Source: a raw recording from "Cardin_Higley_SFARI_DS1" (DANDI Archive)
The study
MeCP2 regulates gene expression; its loss causes Rett syndrome and its excess MECP2 duplication syndrome. The authors used widefield calcium imaging of the neocortex in awake, head-fixed mice to compare large-scale activity in control, MeCP2 knock-down and MeCP2 overexpression animals.

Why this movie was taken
It is one recording of many in that comparison, not chosen for its content: male mouse 112, CRISPR MeCP2 knock-down. Dorsal neocortex, both hemispheres from above; may be rotated or mirrored. GCaMP brightens with pooled neural activity; each pixel pools many cells. Left: fluorescence, fixed contrast. Right: dF/F against each pixel's clip mean, black -3.1% to white +6.7%, smoothed, dim and noisy pixels damped. The authors corrected for blood flow, but midline and rear-vein changes are likely residual blood signal; mottling is noise. 200 frames, 0 to 59.7 s, 0.3 s apart, each averaging 3 raw frames (10 Hz); every 4th line used, enlarged by interpolation. No motion or bleaching correction at conversion. Scale not recorded. No stimulus listed. Wheel speed (2 s means): running about 20 to 34 s (17 to 40 cm/s), briefly about 48 to 50 s (10 cm/s), otherwise near 0; face movement is higher around both bouts, with a smaller rise at 8 to 10 s.

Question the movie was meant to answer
How does dorsal cortical fluorescence vary over time and between regions and hemispheres, and does it relate to running or face movement?

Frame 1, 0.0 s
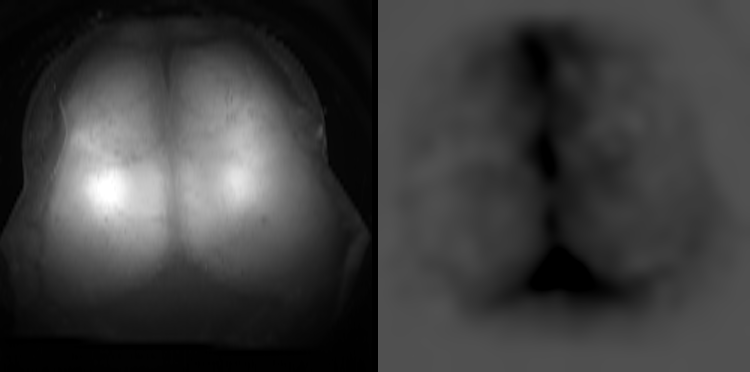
The mouse is sitting still, and its cortex is in a quiet, slightly below-average state. In dF/F, both hemispheres lie evenly just under their clip mean, with no region standing out as active. The two hemispheres meet at the midline, with frontal and motor areas probably toward the narrow end and visual and retrosplenial cortex toward the rear, where the hemispheres diverge. The brighter patch of resting fluorescence in each hemisphere probably reflects indicator level, illumination or optical clarity, since dF/F shows no matching activity there.

When neurons fire, calcium enters and GCaMP brightens, so each point pools spikes and synaptic input from many cells and their processes. In other work on awake mice, running and facial movement accompany arousal: neuromodulators such as acetylcholine and noradrenaline, along with thalamic and corticocortical input, shift activity across wide areas, and callosal axons help keep the hemispheres matched. MeCP2 loss could alter this coordination by changing gene expression and synaptic balance, but one knock-down animal cannot show that. The recording can test whether activity follows the coming movement bouts.

The strongest drop follows the midline and the rear junction, where the large venous sinuses run, so it is probably residual blood signal rather than neuronal silence.

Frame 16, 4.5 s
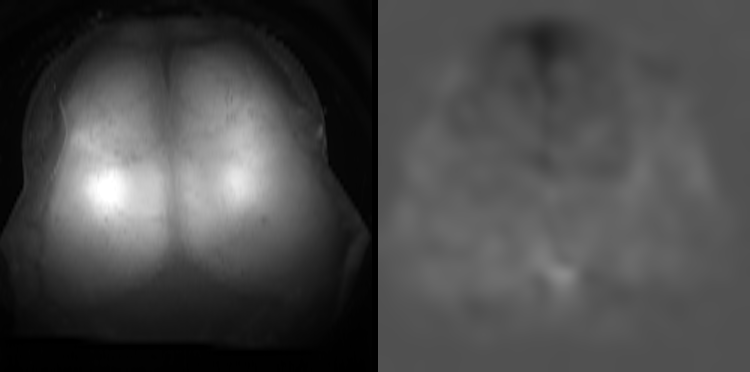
While the mouse sits still, its cortex drifts through small, spontaneous changes shared by both hemispheres. It stays near or below its mean for the first four seconds, with paired dips in the middle of each hemisphere that are faint at 1.5 s and deepest at 2.7 and 3.9 s, at roughly -1.5 to -2%. By 4.5 s, rear and lateral cortex on both sides is slightly above its mean, by roughly 0.5 to 0.8%, while frontal cortex near the midline remains low.

With no running, this is probably ongoing quiet-wake activity. In other work, awake cortex shows the same largely bilateral fluctuations, probably carried partly by callosal axons (PMC6510533), and slow shifts in arousal can bias them. However, one weak rise does not establish a regional response.

The midline and rear sinuses change far more. The rear sinus fades for a moment at 1.5 s, is dark again from 1.8 to 3.9 s, then turns slightly positive. These reversals fit changing blood volume or pulsation better than neurons switching off and on. Because the rear vein rises together with posterior cortex, residual blood signal may contribute there too.

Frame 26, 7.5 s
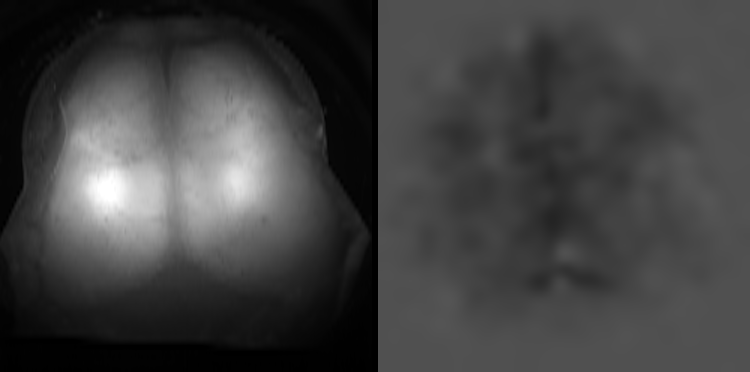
The cortex falls back into a low-activity quiet-wake state, with both hemispheres moving together. The posterior and lateral rise seen at 4.5 s is gone by 4.8 s, so it was a brief fluctuation; a slow arousal shift, suggested earlier, now looks less likely. From 5.1 to 6.0 s, matched dips of roughly 1% sit in the middle of each hemisphere, probably over somatosensory or neighbouring association cortex. A broader decrease comes at 6.6 s, eases within 0.3 s, returns just as broadly at 7.2 s and eases again, leaving a patchy, slightly below-mean cortex at 7.5 s.

Paired dips would fit a shared, brief lull in thalamic and callosal drive, as calcium is cleared and GCaMP dims. A change this uniform could also include residual blood signal or a global brightness offset.

The vessels do not follow one course: the frontal midline drop weakens after 5.1 s, while the rear midline falls sharply at 6.6 s beside a small bright spot. This fits local blood or slight vessel movement better than neuronal firing. The mouse shows at most a trace of wheel movement, averaging 1 cm/s between 6 and 8 s, so running cannot explain these changes.

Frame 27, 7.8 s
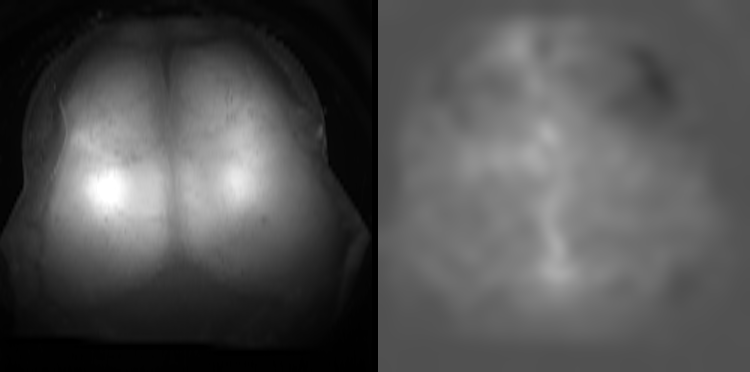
The cortex leaves its low state abruptly: within 0.3 s, most of both hemispheres goes from about 0.7% below its mean to roughly 1 to 2% above it. The wheel averages 1 cm/s between 6 and 8 s, its only movement so far, and face movement rises from 8 s. This may be a small postural or facial movement with a pulse of arousal, with neuromodulatory, thalamic and corticocortical input driving many neurons together. In other work, about half of cholinergic and noradrenergic axons brighten even at brief facial twitches (PMC10238096). GCaMP can brighten this fast, whereas blood-volume responses to activity usually take longer.

The rise is not uniform, which argues against a pure brightness offset. One hemisphere has a stronger band running sideways from the midline, probably over medial motor or somatosensory cortex, while a small area of the opposite frontolateral cortex falls to about -0.9% and its partner on the other side rises only weakly. The midline and rear sinus rise most, reversing the earlier drop, so blood probably adds to the cortical jump. The cortical surface does not shift measurably, which makes sideways brain movement a poor explanation for either the jump or the local dip; a change in focus remains possible.

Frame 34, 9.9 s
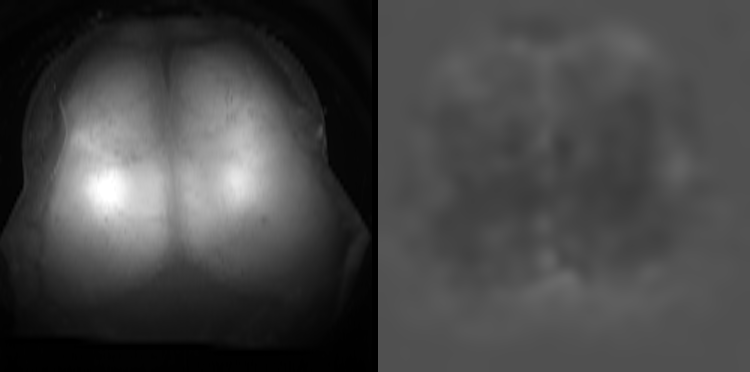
The cortex fires a brief, two-sided burst and returns to its quiet state within about two seconds. At 8.1 s, paired patches of medial cortex, probably limb or trunk somatosensory and neighbouring motor areas, reach roughly 3 to 4% above their mean. The one-sided band at 7.8 s was therefore the leading edge of a bilateral event, probably matched by callosal and shared thalamic drive. The small rise in face movement at 8 to 10 s, just after the wheel's first slight movement, suggests a twitch or postural adjustment with sensory feedback.

By 8.4 s most of the rise is gone, but the paired patches outlast the midline flash at nearly 2%. By 8.7 s they have faded too. At 9.0 s one hemisphere brightens again on its own: its mid-hemisphere and frontolateral cortex climbs to about 1 to 1.5%, peaking near 2.5%, and fades by 9.9 s, while the opposite patch stays near its mean. This could be a second, one-sided sensory or motor event, such as a limb or whisker movement on one side. However, the rear sinus rebounds in the same frame, from about 1.6 to 3.7%, so blood may contribute. The first cortex-wide surge, which collapses together with most of the midline signal, may also be partly blood. By 9.9 s both hemispheres sit just under their mean, perhaps a lull after the burst.

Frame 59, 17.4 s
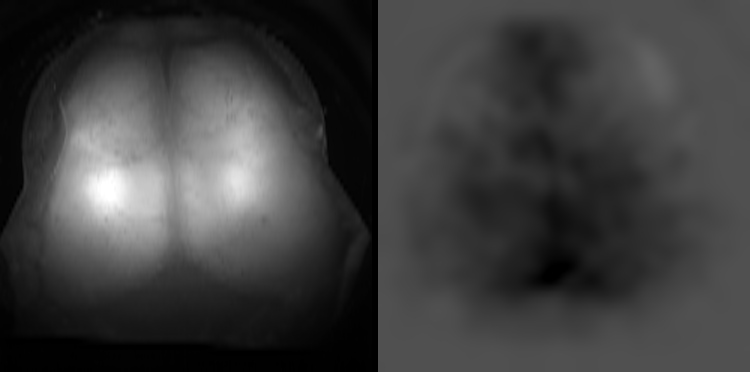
The cortex stays in quiet wake, alternating on both sides between low periods and short returns to its mean. It sinks to roughly -1.3% by 11.1 s, rises just above its mean for about half a second at 12.9 s, and is back near -1.3% by 13.8 s. A longer recovery runs from 14.4 to 15.9 s, peaking at about 0.6% at 15.3 s and reaching 1 to 1.5% in lateral cortex. The cortex falls again at 16.2 s and is about 1% below its mean at 17.4 s. Shared thalamic and callosal drive may be waxing and waning, but blood probably contributes. The sinuses are darkest around 11.1 to 11.7 s, about three seconds after the burst, when activity-driven blood flow would add light-absorbing haemoglobin. At 15.3 s, however, the rear sinus is dark while the cortex is high, so the cortical recovery is not simply blood.

Paired dips recur mid-hemisphere, where they appeared around 5 to 6 s, and remain at 15.0 s after the midline recovers, filling in by 15.3 s. This favours a local cortical change, probably in somatosensory cortex. However, they overlap the brightest resting patches, so optical or blood effects there remain possible. With running due around 20 s, the cortex shows no anticipatory rise yet.

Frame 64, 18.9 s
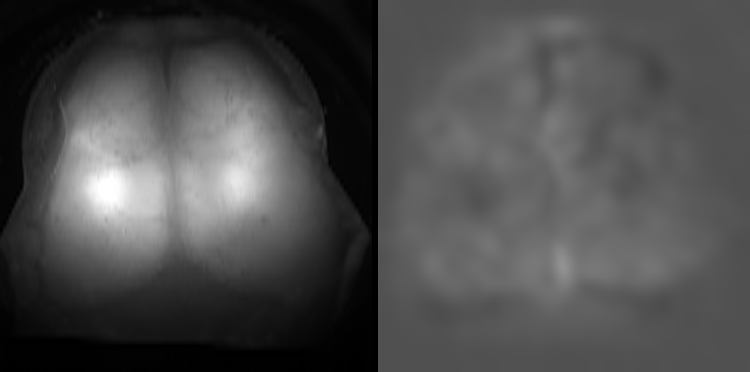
The cortex leaves its low quiet-wake state shortly before the running bout. The low state is deepest at 17.7 s, when the midline and rear sinus also darken sharply, so blood probably adds to it. The cortex partly recovers by 18.0 s and stays roughly 1% below its mean through 18.6 s. Within the next 0.3 s, most of both hemispheres rises to 0.5 to 1% above it, most evenly in posterior and lateral cortex.

This may be arousal and motor preparation arriving through neuromodulatory and thalamic input; in other work, cholinergic and noradrenergic axons brighten in the second before walking starts, along with whisker movement (PMC10238096). Here face movement averages 23 between 18 and 20 s, up from 8 in the previous two seconds, while the wheel averages zero. One frame does not yet establish a sustained state change.

The mid-hemisphere areas lag on both sides, and the rear midline flips positive. The small frontolateral area that dipped at 7.8 s does not join the rise and stays about 0.5% below its mean. It had sunk gradually since 17 s rather than darkening in this step, and the cortical surface does not shift measurably. A local activity or blood difference is therefore more likely there than a brain shift.

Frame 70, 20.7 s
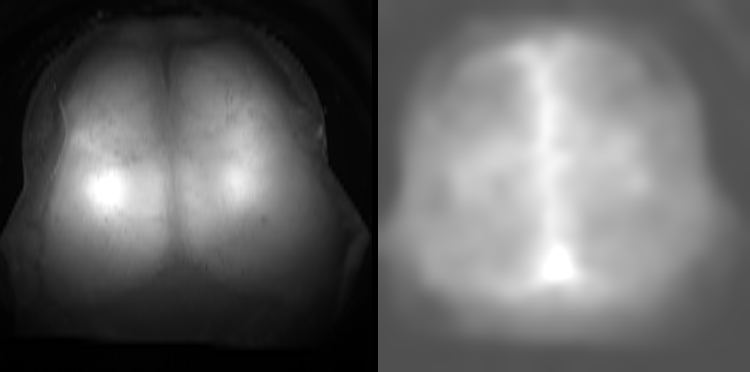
The cortex goes into a strong, two-sided activation as the running bout begins. The rise at 18.9 s was only a brief forerunner: it peaks near 1.5% at 19.2 s and is gone by 19.8 s, so it was not the running state itself. From 20.1 s the medial cortex climbs first while mid-hemisphere cortex is still low. By 20.7 s most of both hemispheres is roughly 3 to 4% above its mean.

Locomotor arousal probably drives this, with neuromodulatory and thalamic input recruiting neurons widely. Paired mid-hemisphere patches, among the last areas to rise, now exceed their surroundings at about 4.5%, probably as limb somatosensory cortex receives stepping feedback; frontolateral cortex rises least, to about 2.5%.

The midline and rear sinus lead and exceed the cortex, and tissue behind it brightens too. In other work, locomotion onset quickly lowers haemoglobin in the large midline draining veins and in meningeal veins (PMC11931294), which would let more light through. In mice expressing activity-insensitive GFP, running onset also gives a small apparent rise of about 1% in visual cortex neurons (PMC12119086). Blood or its imperfect correction therefore probably inflates the rise, and the early medial lead may not be neuronal.

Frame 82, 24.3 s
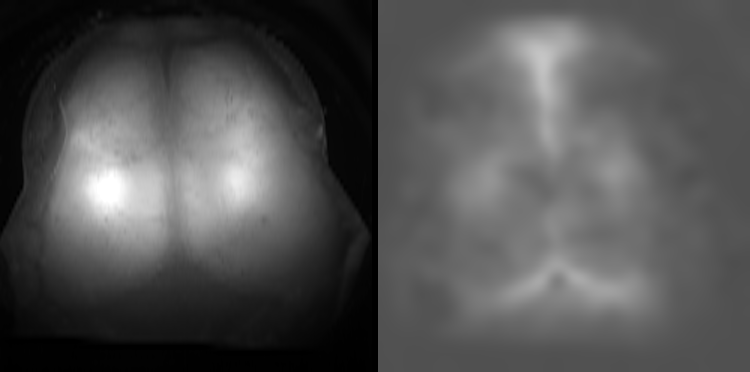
The cortex answers the start of running with a brief surge rather than a plateau. Activity peaks at 21.0 s, with much of both hemispheres roughly 5% above its mean, drops to about 3% by 21.9 s and holds near 2 to 2.5% through 23.7 s. By 24.3 s most regions are back within about 1% of their mean, although the mouse keeps running. The onset probably brings a burst of arousal and sensorimotor input, after which adaptation and inhibition lower pooled activity. In other work, widespread activation at the start of spontaneous locomotion likewise diminishes once steady walking is reached (PMC10120783). Delayed blood-volume growth absorbing light could deepen the fall.

Frontolateral cortex relaxes first, while paired mid-hemisphere patches remain about 2% up at 24.3 s. This supports continuing limb somatosensory input from stepping, as somatosensory areas stay the most activated during steady walking in that work, but the patches overlap the brightest resting cortex, where damping of dim pixels hides least.

The midline saturates at the peak, then its middle fades before its two ends. The rear sinus outlasts the cortical surge and ends as two bright arms around a dark junction, which fits slower blood changes rather than neuronal firing.

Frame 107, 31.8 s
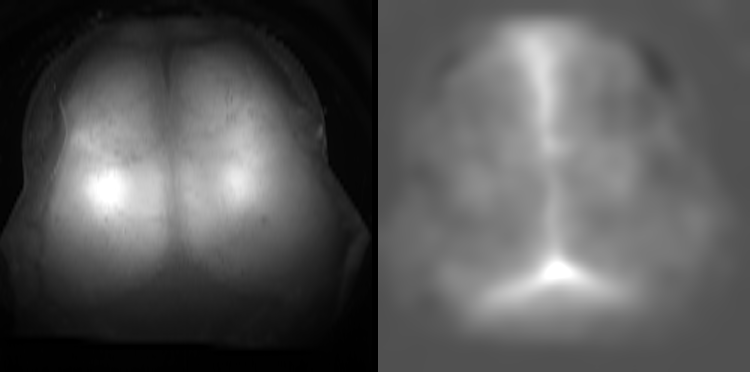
While the mouse keeps running, its cortex activates again and then fluctuates at or above its mean on both sides. The lowest point comes at 24.6 to 24.9 s, about 1% above the mean, and was a trough within the running state; lasting adaptation as its only cause, suggested earlier, now looks less likely. Most of the cortex reaches roughly 3% by 25.5 s, falls to about 0.7% by 28.2 s, rises again to between 2 and 3% at 28.8 s, then varies around 1 to 2% through 31.8 s. The wheel is slowest between 24 and 26 s and roughly twice as fast afterwards, yet the cortex does not rise in proportion, so speed alone does not set the signal. Changing arousal, effort or facial movement probably modulates shared thalamic and neuromodulatory drive; 2 s wheel averages cannot match these swings to individual strides.

The paired mid-hemisphere patches stand out through the trough at about 2%, merge into the broad rise at 25.5 s, and stand out again, weakly, at 28.2 s as their surroundings fall. This persistence supports continuing limb somatosensory input, with the earlier optical caution.

The rear sinus junction goes from dark to saturated by 25.5 s and stays bright, fitting the running-linked loss of blood from large veins. One frontolateral edge dips to about -0.5% at 31.8 s while the other stays at its mean; the cortical surface shows no measurable shift then, so this is probably a local activity or blood difference.

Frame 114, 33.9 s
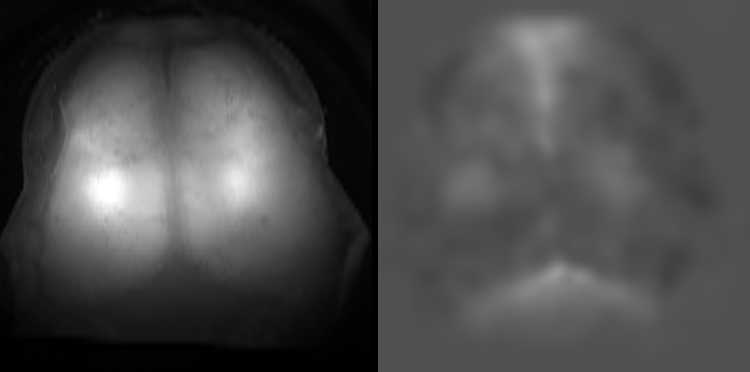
The cortex withdraws from its running state as the bout ends. Most of both hemispheres still fluctuates around 1 to 2% above its mean, dipping at 32.4 s and recovering at 33.0 s, then falls in steps to about its mean by 33.9 s. Locomotor arousal and shared thalamic and neuromodulatory drive are probably waning. The 2 s wheel average cannot show whether this fall leads or follows the last steps.

The paired mid-hemisphere patches remain about 1% up while posterior and lateral cortex sits at or just below its mean. Limb somatosensory cortex may still be receiving feedback from the last steps or from braking, with the same optical caution.

The rear sinus stays near saturation through 33.6 s, then falls to about 2% within 0.3 s, as the middle of the midline fades and the lateral edge of one hemisphere darkens. The cortical surface does not shift measurably at the stop, so sideways brain movement is unlikely to cause this. Blood refilling the large veins as running ends, or a pressure or focus change on stopping, could deepen the final cortical step.

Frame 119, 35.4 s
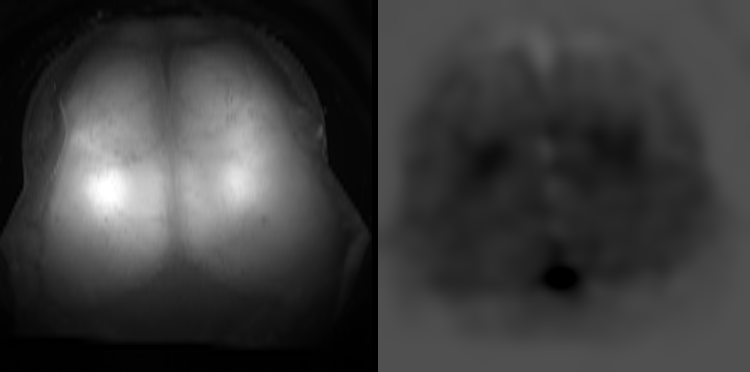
The cortex drops into a post-running low state, deeper than its usual quiet-wake level, and the hemispheres get there slightly out of step. By 34.2 s one hemisphere has lost most of its mid-hemisphere patch and its posterior cortex is sinking, while the other keeps its patch; by 34.5 s both are below their mean. Paired dips then form, first in the leading hemisphere and clearly in both by 35.1 s, reaching about -2% or lower.

These dips overlap the running patches but lie slightly forward of them. Limb somatosensory and adjoining motor cortex have probably lost stepping feedback and motor drive as arousal wanes, perhaps with lingering inhibition. Blood volume left high by the run could also absorb light.

Frontal cortex holds near its mean until 35.1 s, then falls by 35.4 s. In that same step the rear sinus junction flips from bright to black, too abruptly for neurons, so vessel movement or blood probably contributes to this final cortex-wide drop.

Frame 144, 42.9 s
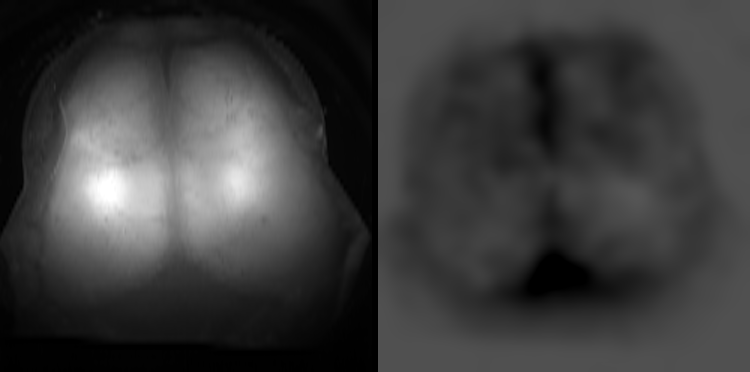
After one brief easing at 35.7 s, the cortex settles into its post-running low state for about six seconds, then recovers about halfway while the mouse sits still. Posterior and mid-hemisphere cortex is mostly 1.5 to 2.5% below its mean from 36.3 through 42.0 s. Frontolateral cortex briefly separates from it at 37.5 to 37.8 s, returning to about its mean on one side and just above it on the other, before sinking to about -1.7% on both sides at 39.9 s. Withdrawal of locomotor arousal and stepping feedback probably holds posterior and somatosensory areas down, while frontal motor networks may follow a partly separate drive.

The paired mid-hemisphere dips persist, one narrowing to a small spot at 36.6 and 41.7 s; a spot that focal could be a local vessel.

The midline and rear sinus saturate dark from 36.3 s, with the dark area swelling again at 39.9 to 40.5 s and shrinking to its smallest at 42.3 s. The rear drop at 35.4 s thus began a lasting change, which favours blood volume over the brief vessel movement suggested earlier, and blood may deepen the cortical low too. By 42.9 s most of the cortex is still about 1% below its mean, with mid-hemisphere and neighbouring posterior cortex closest to recovery in one hemisphere, although the sinus remains dark.

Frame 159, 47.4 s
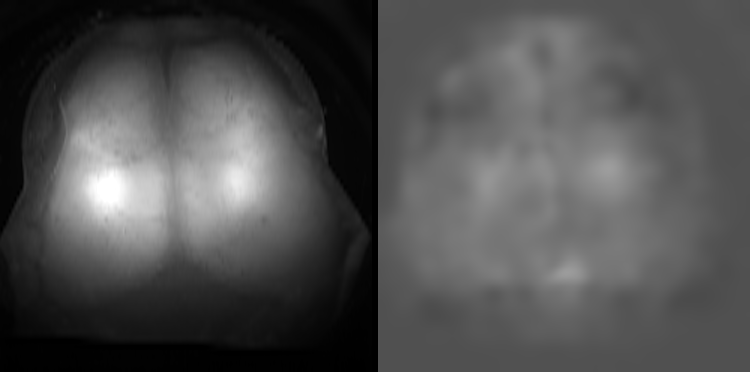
The cortex stays in fluctuating quiet wake for about four seconds, then activates on both sides around the start of the second, brief running bout. After a partial recovery at 43.8 s it dips again, to about -1.6% at 45.6 s with paired mid-hemisphere dips recurring, and is still just below its mean at 46.8 s. The rise begins weakly and broadly at 47.1 s. By 47.4 s most of both hemispheres is about 1 to 1.5% up, and the paired patches reach 2 to 3%.

Arousal and motor preparation probably drive this again through neuromodulatory and thalamic input. The wheel already averages 2 cm/s between 46 and 48 s and face movement is higher, so the rise may equally accompany the first small movements. Unlike at 18.9 s, the mid-hemisphere patches become strongest within 0.3 s of the first rise, so limb somatosensory and motor areas may be engaged early by a postural adjustment.

Frontolateral cortex rises least, with small areas on both sides just below their mean. The cortical surface does not shift measurably, so this probably reflects weaker recruitment or local blood rather than brain movement. The rear sinus partly recovers by 44.1 s, darkens again, then turns positive between 47.1 and 47.4 s; lasting high blood volume after the run therefore cannot explain its whole course.

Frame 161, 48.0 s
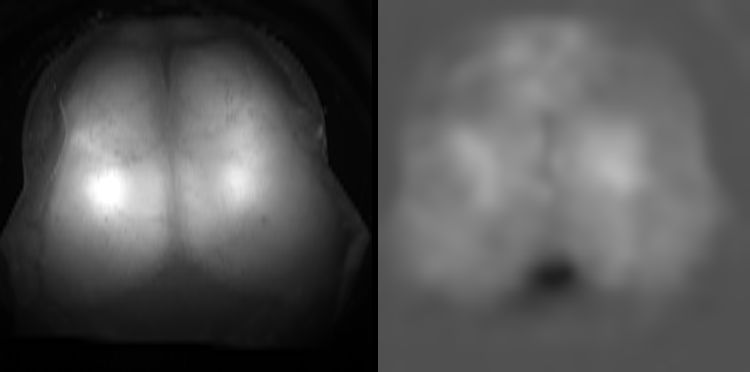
The cortex deepens its activation on both sides as the second running bout begins, so the rise at 47.4 s was not just a one-frame flicker. Most of both hemispheres is now roughly 2% above its mean, and the paired mid-hemisphere patches lead. One reaches nearly 4% by 47.7 s; the other lags, then sharpens into a curved band near 3% by 48.0 s. Limb somatosensory and adjoining motor cortex are probably recruited by the first steps or a postural shift, perhaps unequally because the limbs move asymmetrically. Frontal cortex beside the midline also rises, fitting motor drive and arousal.

The rear sinus peaks at 47.7 s and turns dark within 0.3 s, while cortex keeps rising. At the first bout sinus and cortex rose together; this separation makes a shared blood or brightness artefact less likely for the cortical rise. The flip is probably local vessel movement or blood. The faint frontolateral dips fill in over the same steps, as recruitment spreads forward and outward.

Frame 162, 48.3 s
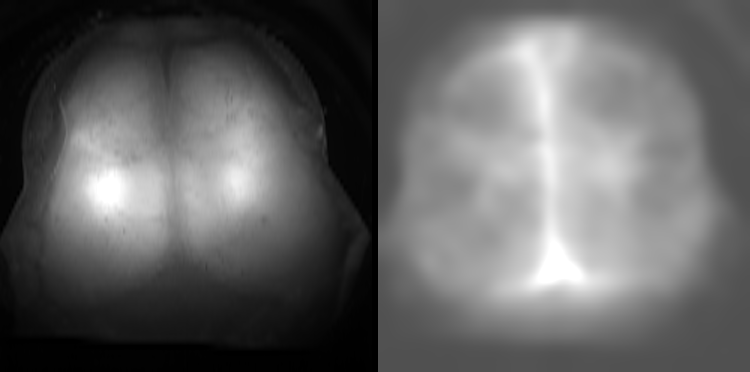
The cortex steps up again as the second bout gets going, with most of both hemispheres rising from about 2% to 3% or slightly more within 0.3 s. Arousal and locomotor drive are probably still recruiting neurons widely through neuromodulatory and thalamic input.

The mid-hemisphere patches remain among the most active cortex, at about 4 to 5%, but this step adds least to them and most to frontal cortex beside the midline and to posterior cortex, so they stand out less as their surroundings catch up. In one hemisphere the curved band breaks up and the strongest activity now lies closer to the midline, perhaps because stepping engages different limb or trunk areas. Frontolateral cortex rises too, but at about 2.3% remains lowest on both sides.

The whole midline brightens and the rear sinus swings from about -2% to saturation, with a halo over the tissue behind it. Neurons are unlikely to explain that swing, so vessel movement, blood or imperfect correction probably inflates this step. The sinus-cortex separation at 48.0 s supports the earlier cortical rise, but not this latest increment.

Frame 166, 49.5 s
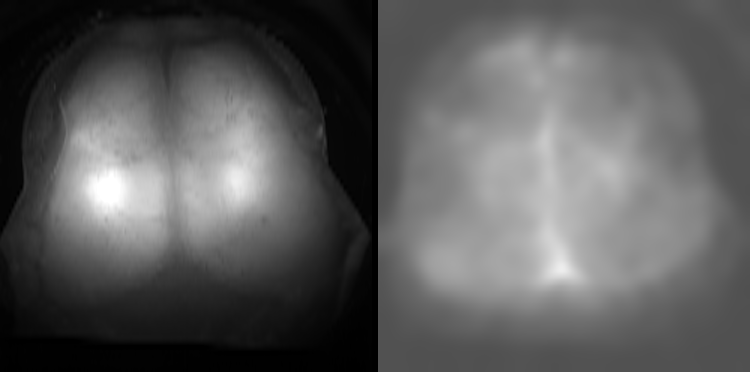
The cortex completes its second running response as a brief, two-sided surge, much as it did at the first onset. The mid-hemisphere patches strengthen to about 5% by 48.6 s, and most of both hemispheres peaks near 5% at 48.9 s, with the patches near 6%. Arousal, thalamic and neuromodulatory drive probably peak together with stepping feedback to limb somatosensory cortex. By 49.5 s most areas are back near 2 to 3%, as that drive wanes or inhibition catches up; the averaged wheel trace cannot show whether the mouse is already slowing.

The rear sinus loses some of its signal at 48.6 s while the patches climb, then is broadest at 49.2 s, when cortex is already falling. The cortical step at 48.3 s therefore looks more neuronal than I allowed, although the shared fall by 49.5 s may include blood or movement. One mid-hemisphere patch and the opposite hemisphere's posterior edge stay slightly higher, while frontolateral cortex is among the lowest.

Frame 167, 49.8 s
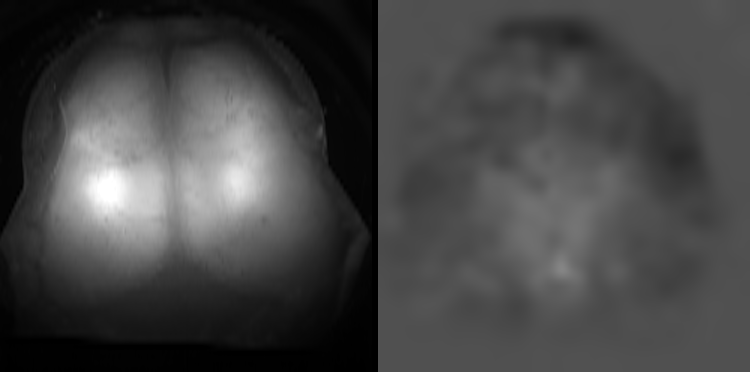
The cortex leaves its second running response abruptly: within 0.3 s most of both hemispheres falls from about 2 to 3% above its mean to almost exactly its mean. As the bout ends, arousal, motor drive and stepping feedback are probably withdrawing together, though the averaged wheel trace cannot place the last step.

Medial and posterior cortex close to the midline, probably retrosplenial and neighbouring areas, stays about 1% up on both sides, while frontal and lateral cortex is at or just below its mean. The mid-hemisphere patches barely stand out now, unlike at 33.9 s, so lingering limb somatosensory activity is not evident after this shorter bout.

The fall is fast for calcium clearance and GCaMP decay alone. The frontal pole and one hemisphere's lateral edge darken most, as the midline fades and the rear sinus drops from near saturation to about 1.5%. This resembles the first stop in speed. Again the cortical surface does not shift measurably, so a sideways brain shift is an unlikely cause; blood refilling the large veins, a pressure change or slight defocus on stopping may exaggerate the cortical drop.

